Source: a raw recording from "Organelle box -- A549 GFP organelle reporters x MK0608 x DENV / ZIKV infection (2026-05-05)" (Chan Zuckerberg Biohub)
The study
Live human lung adenocarcinoma A549 cells carrying one GFP organelle marker and one mCherry virus reporter are filmed with or without dengue or Zika virus, and with MK-0608 (an inhibitor of viral genome replication) or its solvent DMSO.

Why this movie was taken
It is one of 10 Zika + DMSO fields from well G4, part of a systematic collection; it was not chosen for what it shows. Uninfected comparison fields received DMSO (G2) or 30 µM MK-0608 (G3). Top left: GFP-G3BP1, a stress granule marker. Top right: label-free phase, one plane. Bottom left: mCherry pAL17, a Zika translocation sensor; from general knowledge, such sensors are anchored in the endoplasmic reticulum and enter the nucleus once the viral protease cuts them. Bottom right: merge, GFP green, mCherry magenta. Four frames, at 0, 6, 12 and 18 h after the first; filming began a few hours after virus addition (exact delay and dose not given). 0.353 µm per pixel. Spinning-disk confocal; GFP is a maximum projection that may miss some cell depth. Gamma 0.7, fixed contrast, bright parts may saturate; no bleaching, drift or focus correction. Cells can move, divide or detach unseen between frames.

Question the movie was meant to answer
Do the distributions of G3BP1 and the Zika sensor, or the cells' appearance, change over 18 h, and in which cells?

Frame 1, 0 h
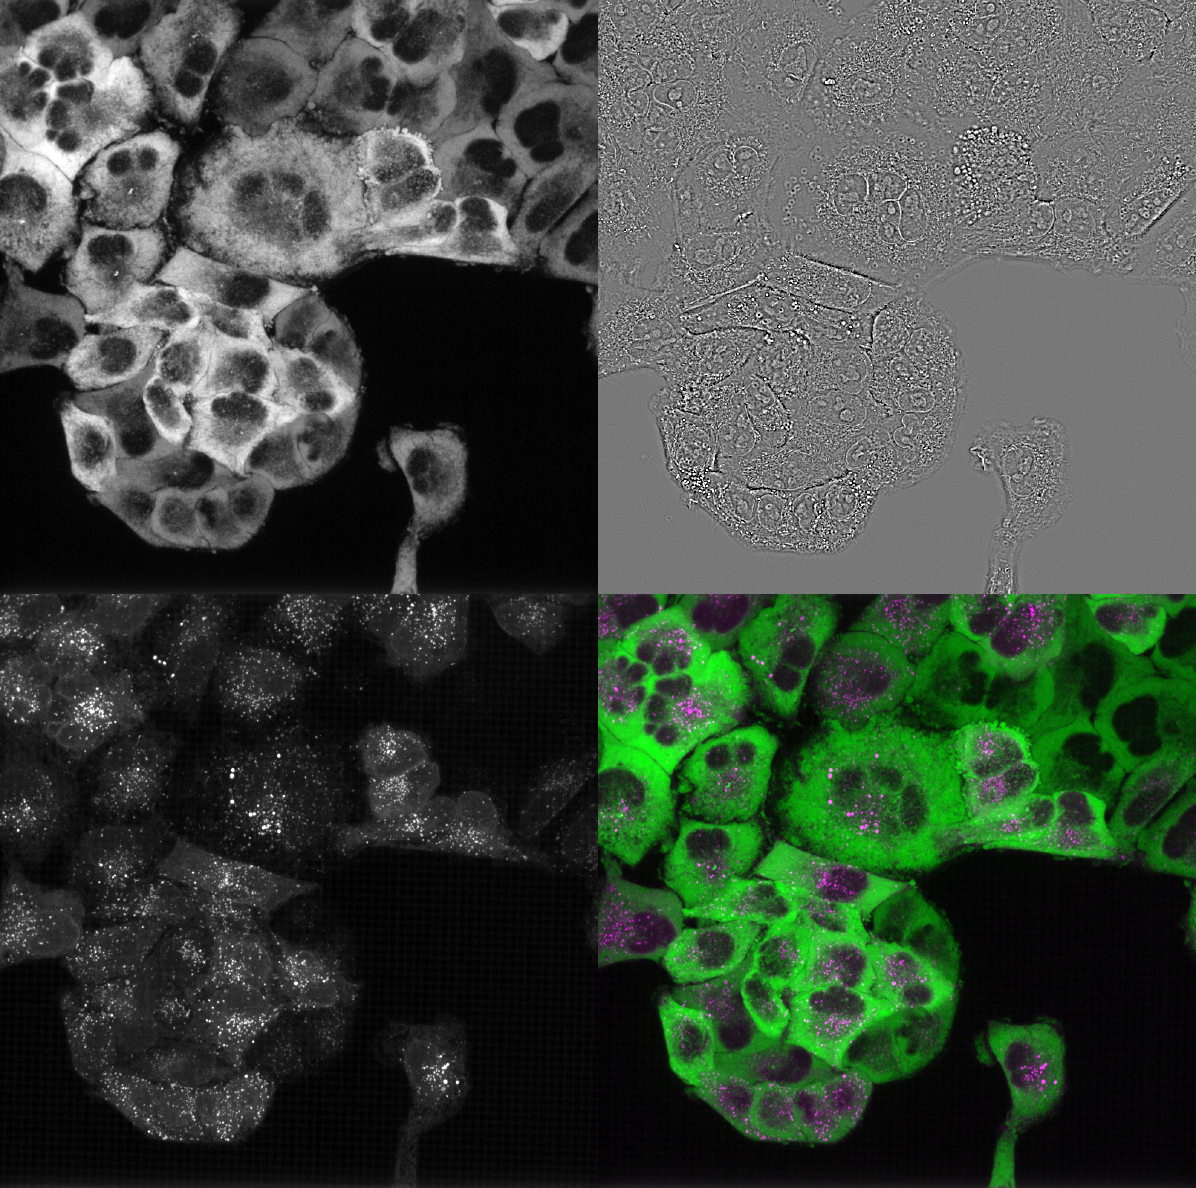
These A549 lung epithelial cells carry two reporters for different sides of a Zika infection. G3BP1 is an RNA-binding protein that normally circulates through the cytoplasm; when stress blocks translation initiation and polysomes run off, it condenses with the released mRNA into stress granules. Zika replicates on endoplasmic reticulum membranes, where its NS2B-NS3 protease cuts the viral polyprotein. The pAL17 sensor should be cut there too, freeing mCherry to enter nuclei. DMSO leaves replication unblocked, so the film asks which cells, if any, accumulate protease activity, and whether they assemble granules or suppress them, as flaviviruses often do in other work.

At this point the cells look unstressed. G3BP1 is spread through the cytoplasm and excluded from nuclei, with only rare small specks; its cell-to-cell differences probably reflect expression level. The sensor sits mostly in puncta, many beside nuclei, perhaps aggregates or lysosomal mCherry, over a faint haze that outlines some nuclei, as expected of an endoplasmic reticulum anchor. Some nuclei look tinted in the merge, but mainly because G3BP1 is absent there; no nucleus clearly outshines its cytoplasm in the sensor channel, so cleavage is not evident. The cells form spread, cohesive sheets beside open substrate. Several have multiple or lobed nuclei, including one giant cell, probably from failed divisions predating infection. One compact pair beside that giant is packed with vesicles; similar cells occur in uninfected wells, so this is not a sign of infection.

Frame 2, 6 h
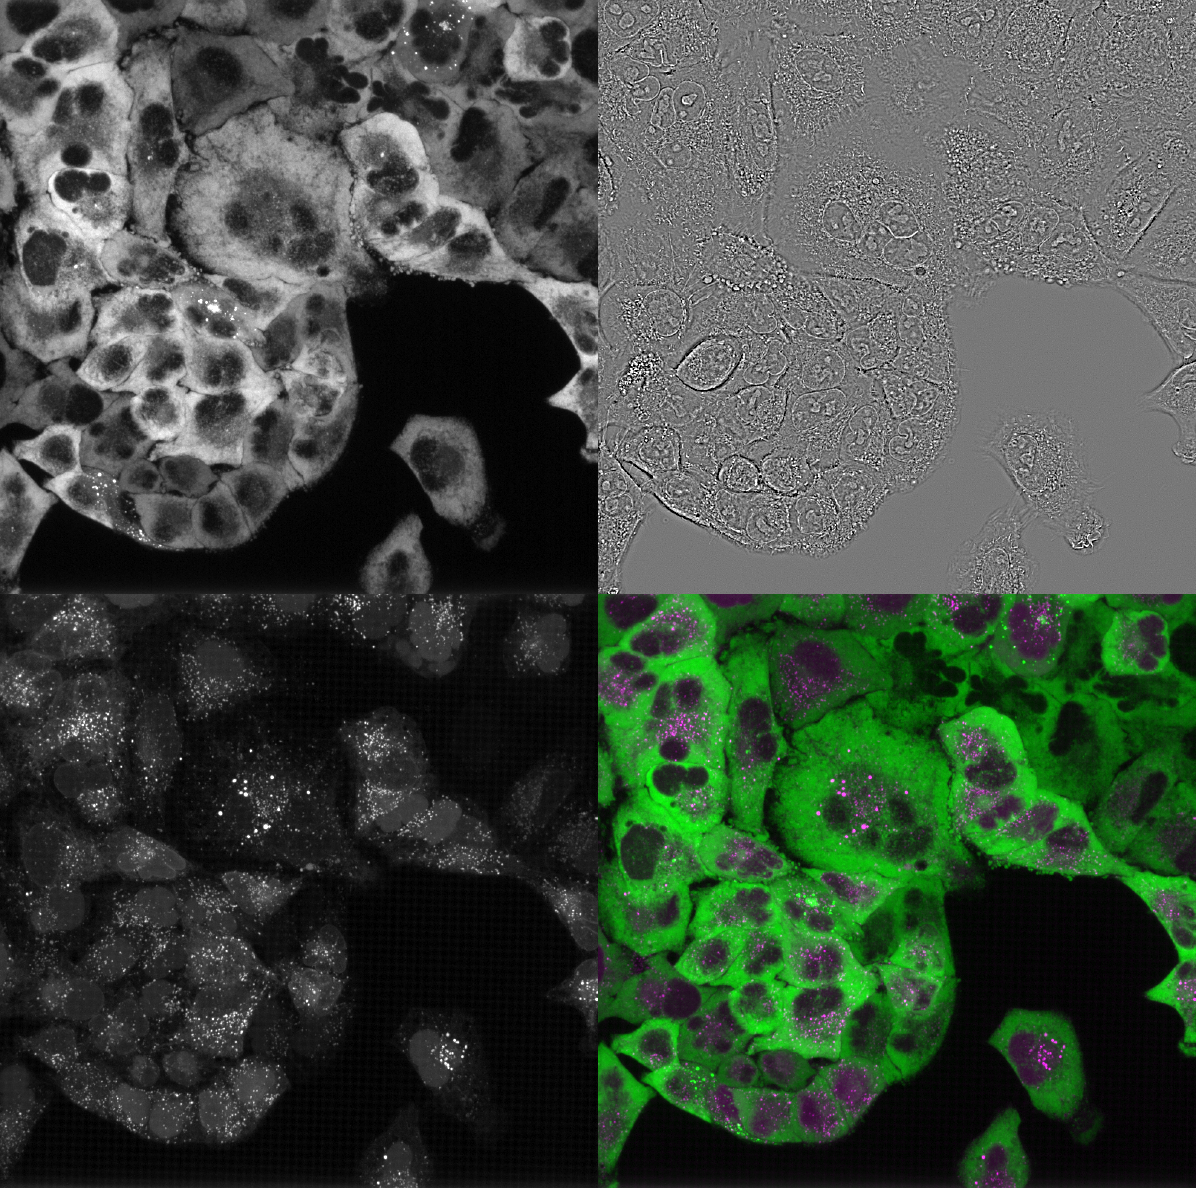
The Zika protease has probably become active in many of these cells, because the sensor has begun to enter nuclei. Smooth mCherry now stands above the surrounding cytoplasm in nuclei of the lower colony, two cells beside the giant, the cell above it and the isolated cell. The rise is modest: about 40% of measurable nuclei exceed their cytoplasm 1.5-fold, against 15% at 0 h and no comparable rise in uninfected DMSO fields. The source is probably the diffuse membrane-bound haze rather than the puncta, which also fade without virus. The giant cell still shows mostly puncta, and cells expressing little sensor cannot report. Nuclear pore damage, reported for Zika protease in other cells (PMC7354628), could assist entry.

G3BP1 has condensed into bright cytoplasmic granules in only about three cells: one within the colony, one at its lower edge and one near the top of the field. These are probably stress granules, perhaps formed after viral double-stranded RNA activates PKR and stalls translation. Most cells with nuclear sensor keep G3BP1 diffuse, as expected if Zika restrains assembly or if stress is still below threshold.

The cells remain attached, motile and probably dividing: two small rounded neighbours in the lower colony look like new daughters. The isolated cell's long tail is gone and a second cell lies where it led, so the tail may have belonged partly to that neighbour. The vesicle-packed pair beside the giant has spread out.

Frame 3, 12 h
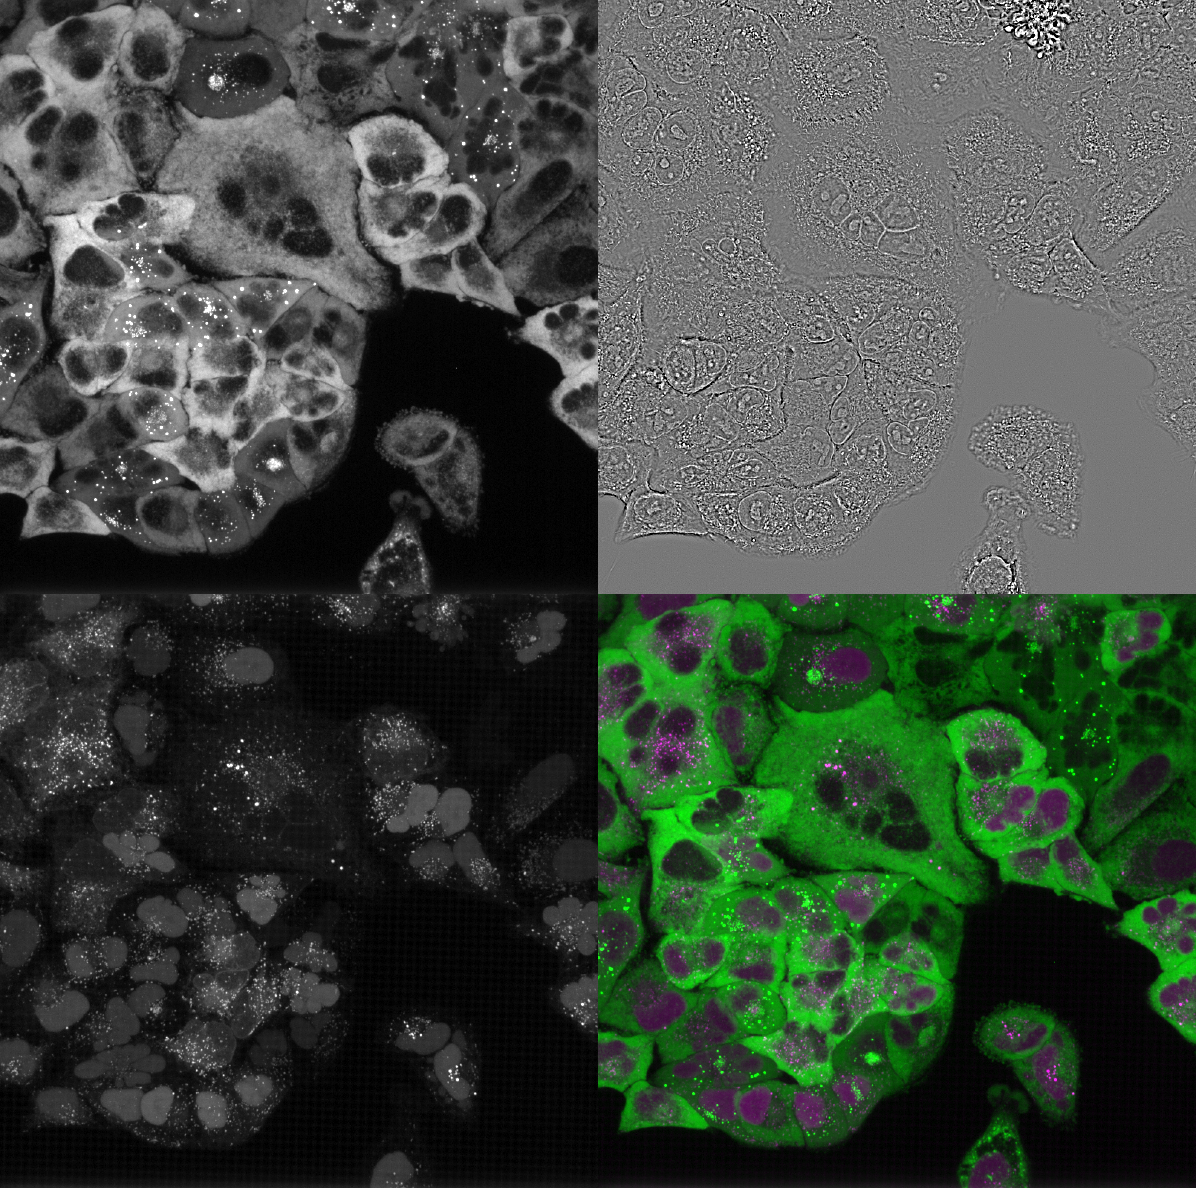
Infected cells are now crossing a stress threshold, probably by sensing viral double-stranded RNA. G3BP1 has condensed in a dozen or more cells, including several colony neighbours, a low-sensor patch right of the giant cell and the cell above it. That last cell had diffuse G3BP1 and a faintly sensor-positive nucleus at 6 h; it now has scattered granules, a large juxtanuclear cluster, a cytosol roughly a fifth dimmer and a brighter nucleus in the sensor channel. Uninfected fields dim only 5–8% over this interval, so recruitment into granules or reduced synthesis probably contributes. PKR-driven stress granules are possible, but A549 cells given synthetic double-stranded RNA form small RNase L-dependent G3BP1 bodies instead (PMC7008361), and this marker cannot separate the two.

Nuclear sensor has strengthened widely: over half of measurable nuclei now exceed their cytoplasm 2.5-fold, almost none of which do so in uninfected fields. This supports continued viral protease activity. Several nuclear-sensor cells beside the giant still lack granules, so the two responses are not locked together, and restraint by Zika can explain only some cells. The giant shows neither response, and neither do several multinucleate, puncta-rich cells at the upper left, so infection or its progress is uneven.

The isolated cell has probably divided; both cells now there have sensor-filled nuclei. G3BP1 in the cell below them has a bright, net-like texture. A shrunken, blebbed, sensor-bearing body at the top has probably died; it lies where the granule-bearing cell was at 6 h and is probably that cell.

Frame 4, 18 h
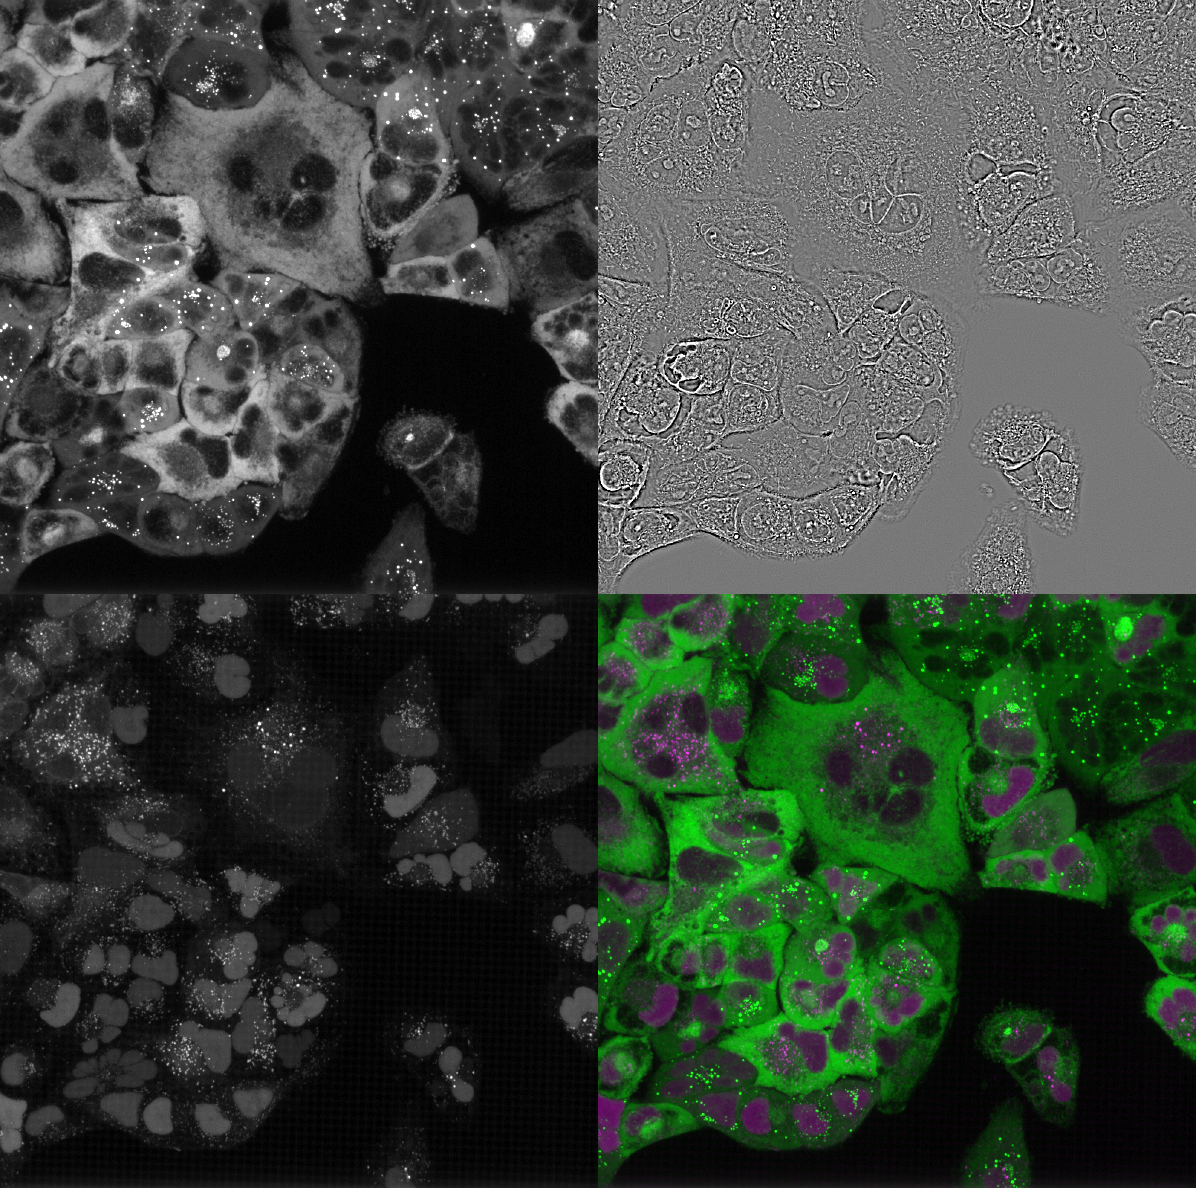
Infection has probably entered a remodelling phase. Smooth, sharp-edged spaces have appeared beside nuclei in the group next to the giant, the colony, the isolated pair and the upper right. Those examined closely are poor in G3BP1 and lack nuclear sensor, so they are probably vacuoles, though some could be gaps between cells. Uninfected fields at this time show nothing comparable, and Zika can swell endoplasmic reticulum into vacuoles (PMC6971992). Some sensor-filled nuclei curve around rounded juxtanuclear zones holding hazy G3BP1, though thicker cytoplasm would also look brighter. In A549 cells, Zika replication vesicles cluster on one side of the nucleus within a microtubule cage (PMC13288479). Lobed or indented nuclei are just as common at 0 h and without virus, so shape alone is not evidence.

Granules have spread, but in no fixed order with the sensor. The top cell beside the giant, with no clear nuclear sensor at 12 h, has gained both nuclear sensor and granules since. One lower neighbour, already nuclear at 12 h, now holds small granules. Yet the crescent-nucleus cell between them, among the strongest nuclear signals at 12 h, still has none, so sustained suppression remains possible there. Beside it, mCherry and G3BP1 fill one cell without a distinct nucleus, perhaps through division or a failing nuclear barrier. The cell above the giant has replaced its large cluster with many smaller granules, so these condensates remain dynamic.

The giant stays granule-free, but weak mCherry now fills its nuclei above the cytoplasm: a late sensor response. Several puncta-rich cells at the upper left still show neither response. Most cells remain attached, so widespread death is not evident by 18 h.

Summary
Zika makes its proteins on endoplasmic reticulum membranes, where its protease should also cut the sensor and free mCherry to enter nuclei. G3BP1 reports a host response: it condenses with stalled mRNA when translation is blocked. At 0 h neither response was evident: the sensor was mostly punctate and G3BP1 diffuse apart from rare specks. By 6 h many nuclei held modest mCherry, while only about three cells had obvious granules. By 12 h over half of measurable nuclei exceeded their cytoplasm 2.5-fold and a dozen or more cells had G3BP1 condensates, often against a dimmer cytosol. By 18 h granules had reached further cells, vacuole-like spaces had appeared, and some sensor-filled nuclei curved around juxtanuclear zones with hazy G3BP1. Across the field, nuclear sensor became widespread before granules did, but individual cells followed no single order. Most cells stayed attached; one shrunken, blebbed body at 12 h, probably the granule-bearing cell seen there at 6 h, was probably dead.

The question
Yes, all three change, in many but not all cells. Sensor redistribution is modest from 6 h and strong at 12 and 18 h in much of the colony, part of the group beside the giant, the isolated cells and cells at the edges. G3BP1 condensation is clear in a growing subset at 12 and 18 h, including low-sensor cells at the upper right. Vacuole-like spaces are clearest at 18 h. The giant stays granule-free but gains weak nuclear sensor by 18 h; several puncta-rich cells at the upper left change in neither marker. Uninfected fields with DMSO or MK-0608 kept almost all nuclei below the 2.5-fold level and showed no comparable rise in granules, and a second field of this Zika well repeated both changes, so they probably follow infection. Fading sensor puncta and lobed nuclei occur without virus and are not evidence of it. Single wells, six-hour gaps, cell movement and uneven sensor expression limit certainty and prevent exact timing in each cell.

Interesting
1. Nuclear sensor and granules are only loosely coupled. Beside the giant, one cell gained both between 12 and 18 h, one already nuclear cell gained granules, and one strongly nuclear cell had none at either time. Condensation may need a separate signal, such as accumulated double-stranded RNA, or may be suppressed in some cells. Moderate confidence; film every 15 minutes, then stain double-stranded RNA, and compare PKR- and RNase L-knockout cells.

2. Condensates differ in form. Some cells hold scattered granules, others one large juxtanuclear body; above the giant, a large cluster at 12 h became smaller granules by 18 h. They could be different assemblies or stages of one. The forms are clear, their identity uncertain; test with poly(A) RNA, eIF3 and NS3 staining, and cycloheximide, which dissolves canonical stress granules.

3. The multinucleate giant responds late and weakly: its nuclei fill with mCherry only by 18 h, without granules. Its large volume might dilute viral products, or it may have been infected later or express little sensor. Low confidence from one cell; stain envelope protein and double-stranded RNA across many giant cells, normalising to sensor level and cell volume.

